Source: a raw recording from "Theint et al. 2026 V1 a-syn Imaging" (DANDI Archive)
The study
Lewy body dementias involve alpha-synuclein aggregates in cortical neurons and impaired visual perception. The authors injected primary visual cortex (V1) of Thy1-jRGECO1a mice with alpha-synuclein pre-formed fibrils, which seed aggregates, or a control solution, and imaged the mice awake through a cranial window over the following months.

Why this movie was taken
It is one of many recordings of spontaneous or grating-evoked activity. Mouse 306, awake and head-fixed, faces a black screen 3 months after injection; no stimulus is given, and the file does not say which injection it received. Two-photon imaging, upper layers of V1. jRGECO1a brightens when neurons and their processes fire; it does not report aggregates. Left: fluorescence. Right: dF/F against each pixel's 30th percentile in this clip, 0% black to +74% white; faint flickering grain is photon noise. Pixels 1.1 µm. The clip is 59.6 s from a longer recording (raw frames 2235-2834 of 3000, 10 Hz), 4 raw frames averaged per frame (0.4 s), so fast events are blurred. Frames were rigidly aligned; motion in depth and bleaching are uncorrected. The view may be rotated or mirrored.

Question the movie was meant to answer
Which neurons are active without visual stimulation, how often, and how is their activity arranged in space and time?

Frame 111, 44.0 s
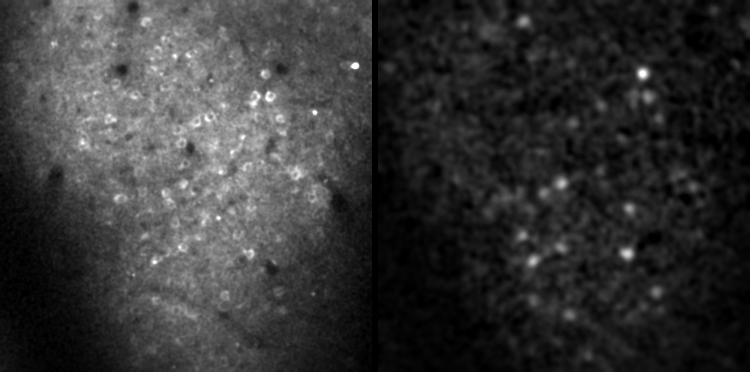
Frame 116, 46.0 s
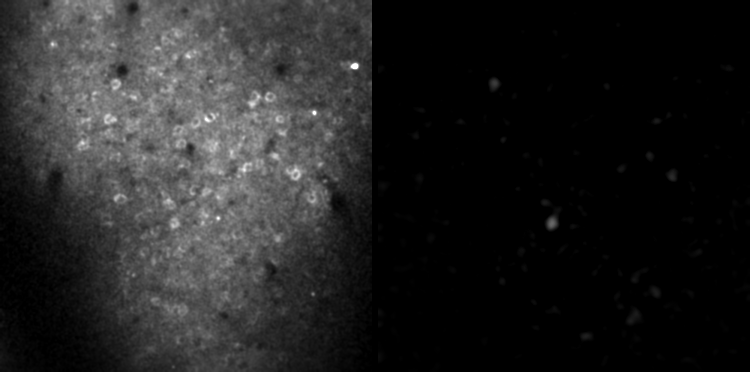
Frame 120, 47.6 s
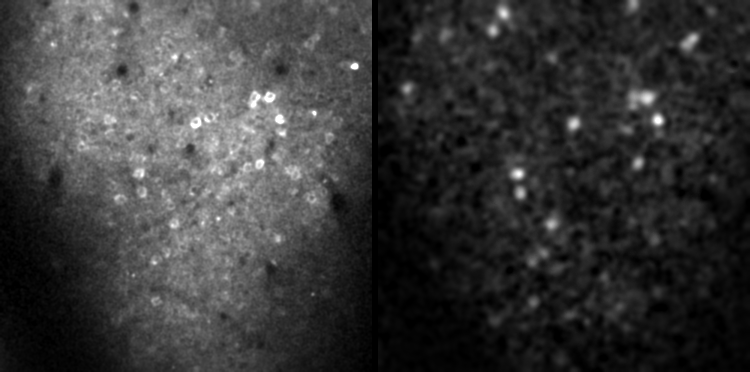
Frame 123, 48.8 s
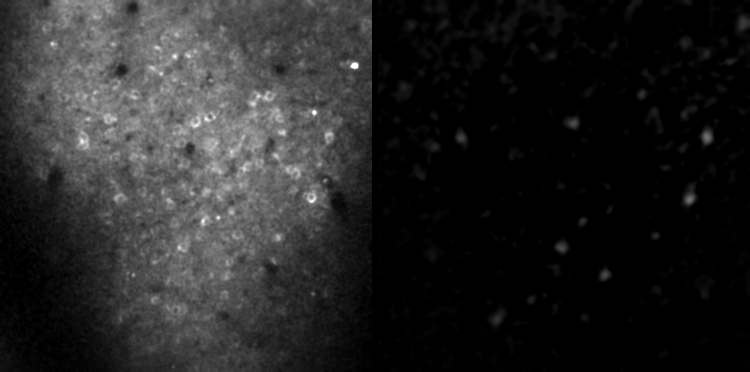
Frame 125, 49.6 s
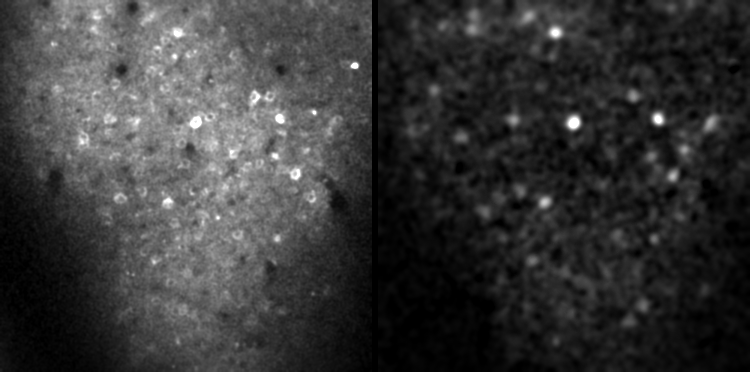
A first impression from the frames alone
A local assembly stays active while the rest of the patch is silent, and the same neighbourhood is used again. At 42.4 s most of the patch is below baseline, yet several somata around and below the upper pair are raised together. Cells in the same neighbourhood are active at 40.8 s, and again at 56.0-57.6 s after the 55.6 s fall, including a small soma cluster with diffuse local signal at 56.0 s. The summary reports no overall distance dependence of paired activity. These frames suggest that local grouping may appear specifically during lulls, when shared drive no longer masks it, or that group events re-ignite from this site. Both are guesses from a few episodes.

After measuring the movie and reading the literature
Neighbouring cells stay active in some lulls
In one spontaneous clip from mouse visual cortex a few nearby neurons do fire in some quiet moments, but the area is over-represented in only 12 of 23 lulls, mostly because of three cells that shared one busy spell, and activity does not restart from there.

What could not be tested comes first. The full 300 s recording was not available, no optogenetics is possible, and the source paper could not be opened. The two tests the interpretation most needs, near grouping in lulls beyond the cells' own rates and recovery from this site, were run and came out against it.

Spontaneous activity in this clip is a field-wide rise and fall of neuropil with single neurons flashing on top. The first reader saw several somata around the upper pair stay lit while the field darkened, and the neighbourhood used again. The somata are there: rings brighten at frame 107 and 141-144, and this 16% of cells gives a third to a half of the active cells in most of those frames. But counted over all lulls the area exceeds its usual share in 12 of 23, and in 5 of 12 before frame 100. The rest of the patch is quieter, not silent.

Nearby co-activity in lulls is what each cell's own rate predicts (p 0.82), as in the five other movies. Near-far correlation does not differ between low and high frames in any movie. At 21 recoveries, 90 of 434 newly active cells lie here, its usual rate (p 0.70). The diffuse glow at 141 is ordinary.

Three neighbours explain most of the impression. Uncorrelated in frames 1-99, they were jointly busy in frames 130-146. Leaving that spell out drops the lull excess from 0.046 to 0.024 (p 0.13); leaving the trio out drops it to 0.015, lower than nearly any matched removal. Why they became busy is untested.

Measurements against this reading: the area's excess is p 0.028; its late within-epoch excess was matched by none of 48 shifts; the map-wide test is p 0.021 against shifts, though 0.164 against shuffled positions; the named cells are coactive above random sets late on; and the trio stays correlated in late frames outside the spell. Cells and times were mostly picked after the event. Mouse 301 and the grating movie each have some disc over-represented in lulls, and mouse 301's survives detrending: a lead, uncorrected.

Averaging to 0.4 s cannot create these cells but may merge sequential firing, and a 60 s excerpt can make one spell look like a preference. The positive control found an inserted group in 12 of 20 runs, so a weak effect could be missed.

The nearest paper opened, PMC5519560, already describes weak distance decay of V1 correlations under coherent neuropil, and PMC8376248 transient spontaneous ensembles. Nothing new is established, and no link to synuclein can be made because the injection is unknown.

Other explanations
1. Lull-specific local assembly, about 10%. For: max-disc lull excess 0.069, p 0.021, and 0.117, p<0.01 at the lowest 15%, against shifts of the state label; the position null at 15% is borderline (p 0.056). Against: position null p 0.164 at one third; detrended neuropil p 0.099; low-minus-high near-far correlation 0.006, p 0.30; 12 of 23 lulls.
2. Re-ignition from this site, about 3%. Against: onset share p 0.70.
3. A real local ensemble with slow, not lull-tied, activity, about 15%. For: late coactivity in and outside the spell. Against: one spell, cells chosen afterwards, no correlation in frames 1-99.
4. Depth motion, leakage or scaling as the whole story, under 5%. Against: seen in raw fluorescence as rings; bright static bodies do not follow neuropil (r -0.03, -0.18, -0.04); saturation 0.05%. (272,96) and (255,106) are only 20 px (22 um) apart, so leakage between them is possible; (259,162) is 56 px away.
5. Excerpting and averaging: one plane, so no projection. The 0.4 s averaging cannot create lit cells but can merge sequential firing into co-activity. Cutting 60 s from 300 s could well make one spell look like a preference of the area; the full recording was not available.

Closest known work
Nearest opened: PMC5519560 (passages read): mouse V1 layer 2/3; cell-to-cell noise correlations ~0.05 awake, falling about 18% from <60 to 180-210 um, with neuropil coherent to at least 200 um. Same: weak distance dependence under a coherent field-wide signal. Differs: gratings, and anaesthesia v quiet wakefulness rather than momentary lulls.
PMC8376248 (passages read): stable and transient spontaneous ensembles in awake mouse V1. Same: coactive groups that come and go. Differs: the passages read do not tie them to lulls or local patches.
PMC8643497 (passages read): fibril-seeded mice, somatosensory cortex; pairwise correlation unchanged when stationary, raised with whisking. Differs: region; no spatial analysis in the passages read.
PMC13171287 and PMC4974656: abstract openings only, on population coupling and local ON/OFF states in macaque, and weak tuning clustering in mouse V1.
Left as new: nothing established; a lull-specific local group was not found in print but was not demonstrated here either.

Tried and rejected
Pairwise correlation by distance in low, mid, high frames, six movies: main low near-far 0.0052, p 0.096; mid p 0.056; mouse 1148 p 0.034 (low) and 0.032 (high). Low v high differed in none (p 0.21-0.88). A small effect is not excluded.
Positive control for the co-activity test: one inserted group (6 cells, 5 lulls) found in 12 of 20 runs in main, 8-19 of 20 elsewhere: moderate sensitivity. It was run against the position null only, not the time-shift null.
Position shuffles in main gave near excess at low (p 0.023), mid (0.003) and high (<0.01) frames alike, gone against time shifts (p 0.82, 0.52, 0.70).
Moran clustering of population coupling: p 0.31 in main, p 0.018 in the grating movie only.
Disc test in the other movies, 5 movies x 2 thresholds: below 0.05 in 6 of 10 against label shifts, 2 of 10 against position shuffles (mouse 301, 0.077, p 0.006; gratings, 0.323, p 0.008, 65 active events). Mouse 301 also passes with detrended neuropil, and keeps 0.06 without its top three cells. This goes against my reading as a general statement and is left as a lead. The label-shift null ignores unequal cell rates across positions, hence less weight.
Same-field registration with sister recordings: peaks 0.11-0.13 at arbitrary angles, not accepted.
Not possible here: full-recording map of recovery leaders; optogenetic stimulation.

